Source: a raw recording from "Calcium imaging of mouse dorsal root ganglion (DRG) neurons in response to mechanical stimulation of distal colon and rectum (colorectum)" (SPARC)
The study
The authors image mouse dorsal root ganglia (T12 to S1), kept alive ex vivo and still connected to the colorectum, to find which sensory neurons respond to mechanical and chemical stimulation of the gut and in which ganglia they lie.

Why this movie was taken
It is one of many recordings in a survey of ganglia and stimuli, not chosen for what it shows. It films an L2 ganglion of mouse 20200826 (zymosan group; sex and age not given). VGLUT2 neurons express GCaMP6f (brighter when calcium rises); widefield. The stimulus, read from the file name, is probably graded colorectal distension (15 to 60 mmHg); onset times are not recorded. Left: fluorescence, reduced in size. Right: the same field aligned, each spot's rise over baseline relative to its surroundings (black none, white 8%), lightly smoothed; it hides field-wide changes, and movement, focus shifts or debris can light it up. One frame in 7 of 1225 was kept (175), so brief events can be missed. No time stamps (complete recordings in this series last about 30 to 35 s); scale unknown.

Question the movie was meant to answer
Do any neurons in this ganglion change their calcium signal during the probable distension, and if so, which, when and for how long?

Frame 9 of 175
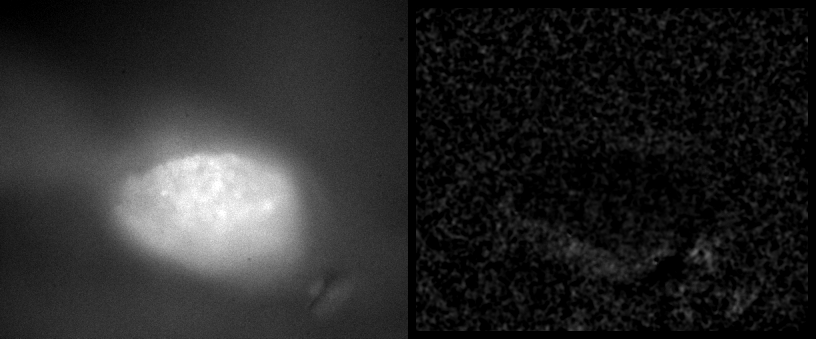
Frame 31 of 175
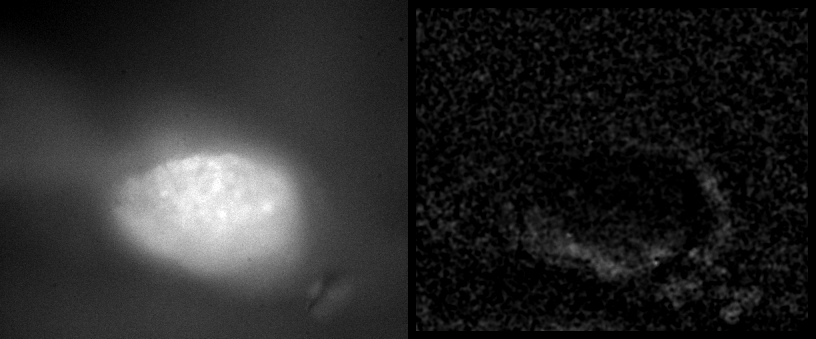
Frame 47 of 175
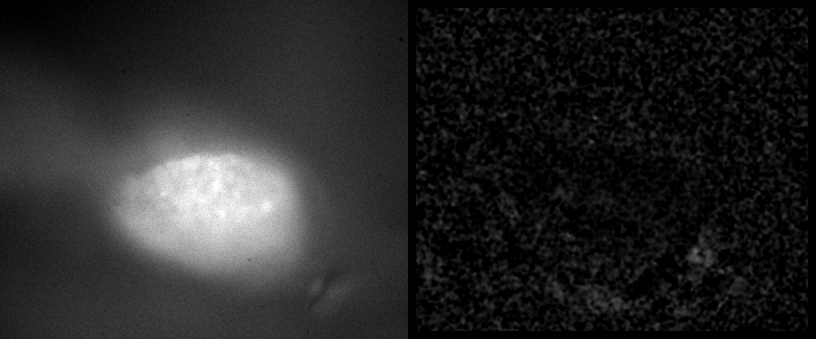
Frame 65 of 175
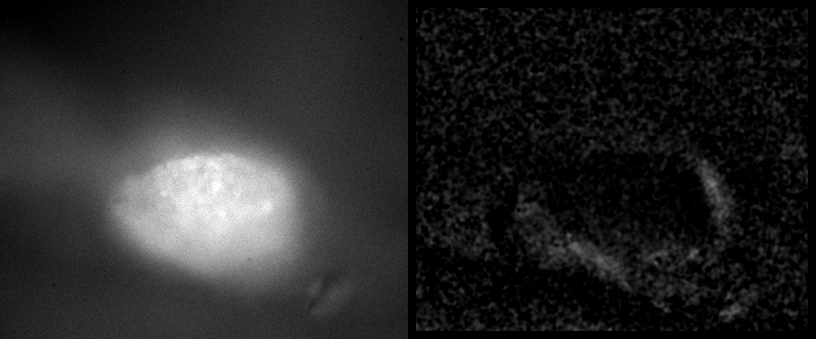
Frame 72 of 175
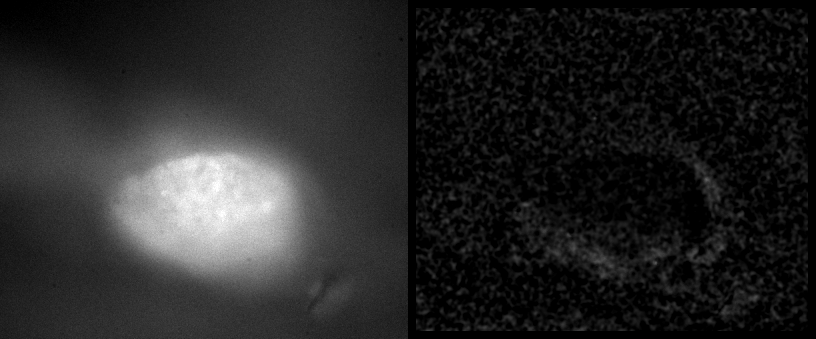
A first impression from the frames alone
Four equal, evenly spaced holds make the ganglion's position an unintended record of the probable pressure steps. Seen: the ganglion leaves rest at about frames 9, 41, 73 and 106. Each hold lasts about 24 kept frames, with 8 or 9 of rest between, and no fifth hold follows. Known: a similar preparation used 15, 30, 45 and 60 mmHg steps of 5 s (PMC6513768). Inference: the onset times missing from the file could be recovered from tissue motion here, and perhaps in sibling recordings. At 35 s per recording a hold is about 4.8 s, close to 5 s; at 30 s it would be about 4.1 s, a poorer match. No pressure trace confirms the cause.

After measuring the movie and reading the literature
Ganglion jolts probably mark gut-stretch timing
In this recording the nerve ganglion is shifted four times at even intervals, and the same on/off rhythm is clear in three of four other recordings labelled gut stretching and not found in the one gut-flow recording, so the movement, which the authors already describe as a nuisance, probably marks when the gut was inflated.

A ganglion tethered to the gut is moved when the gut is inflated. Does that movement preserve the lost stimulus times? The decisive test, a valve or pressure log, was not available, and the true frame rate is unknown; the cause is therefore inferred.

Seen in the main movie: the ganglion leaves rest at frames 8-9, 41, 73-74 and 106 and returns at about 33, 65, 97 and 130. Holds last about 24 kept frames, rests 8-9. Shifts are 0.5, 1.2, 3.3 and 7.7 pixels against jitter of about 0.1. Dust stays still, so the camera did not shift. The holds are equal in length only; the first release is weak, and the fourth hold drifts and blurs.

The cycle is clear in 3 of 4 other distension-labelled movies. A second recording of the same ganglion fits the same frames (p=0.006), though a looser test does not reach significance (p=0.13) and a free scan prefers other values. Two other mice start later, at about 33-36, and show 8 of 8 and 7 of 8 scheduled events (p=0.0025 each). A fourth mouse is inconclusive: 3 of 8 events, the same as the shear movie. The shear movie shows one long shift instead. A timetable added to it artificially is found at 0.25 pixels but missed at 0.1, so smaller movements there are not excluded.

Could processing have made this? The left panel, not the aligned and smoothed right one, was measured. Keeping 1 frame in 7 blurs the timing by up to seven raw frames and could alias a fast rhythm, which is unlikely to give four flat-topped holds with a quiet lead-in and end. Equal spacing across movies assumes equal thinning. Prior alignment in the other mice's stacks would shrink motion and leave residues, so those sizes mean little.

The best explanation is the valve programme for four rising pressures (about 85%). The rise in shift fits it in the main movie, but in the sibling only the last hold stands out. The first reader's 5-second match is no test: it needs 33.6 frames per second, while the paper gives 50 and the record 60.

The nearest paper, PMC7991386, already reports that distension moves the ganglion by tens of micrometres and, by its caption, plots every frame's shift. What remains is a practical reading of missing times, not found in the passages read or the searches, and a warning that brightness changes locked to these holds may not be neuron responses.

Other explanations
1. Stage, focus or other apparatus steps driven by a timer: about 7%. Static dust rules out a camera shift, not a stage or bath movement. The single-hold shear pattern speaks against a fixed timer, but is one movie.
2. Spontaneous colorectal contractions: about 4%. The same cycle in three mice speaks against it.
3. Pump or other periodic disturbance, including a faster one aliased by keeping 1 frame in 7: about 3%. A start after a quiet lead-in, four flat-topped cycles and then a stop fit a programme better; unthinned frames would settle it.
4. Chance or registration noise: about 1% for the main movie; larger for other5.
5. Main and other2 being one run seen by two cameras: unlikely. Shift at 106 is 8.7 against 2.8 px, and within hold 4 the traces anti-correlate (-0.52, -0.43). Across the whole run vertical shift correlates 0.85, as a shared timetable would give.

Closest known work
PMC7991386 (opened in part), the nearest: same group, preparation and four-step protocol, with ganglion shift during a distension run already plotted. What is left as new: the 24/8 timetable read from movement, its recurrence in 3 of 4 other distension movies, and its use to restore missing times.
PMC6513768 (opened in part): 15/30/45/60 mmHg 5-s steps, 27-s recordings at 100 fps, and a warning that DRG movement must be small. Differs: other microscope, no shift trace in the text read.
PMC6305597 (not opened; abstract opening only): real-time motion correction in two-photon imaging; no recovery of stimulus timing in the text shown.

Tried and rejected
Whole-field phase correlation gives smaller steps than gradient registration on bright tissue, probably because fixed background dominates.
Free comb scans do not single out 32.25/24 in main, other2, other5 or shear; its percentile among 470 combinations is 0.996, 0.898, 0.847 and 0.649, and 0.981 and 1.000 in other6 and other9.
Main's exact frames fail in other5, other6 and other9 (p=0.12-0.14; shear p=0.08); start was then left free with period and hold fixed from main. This was a choice made after that failure, though the shuffle test rescans the start too.
Spot brightness in the L2 sibling follows holds 3 and 4 in all eight chosen spots at once, so it is read as motion or focus, not neuron responses.
Stacks other than the two of mouse 20200826 show changing borders, apparently from earlier alignment, so shift sizes cannot be compared between mice.
Earlier claim of agreement in 4 of 4 movies and four mice withdrawn: other5 does no better than shear.

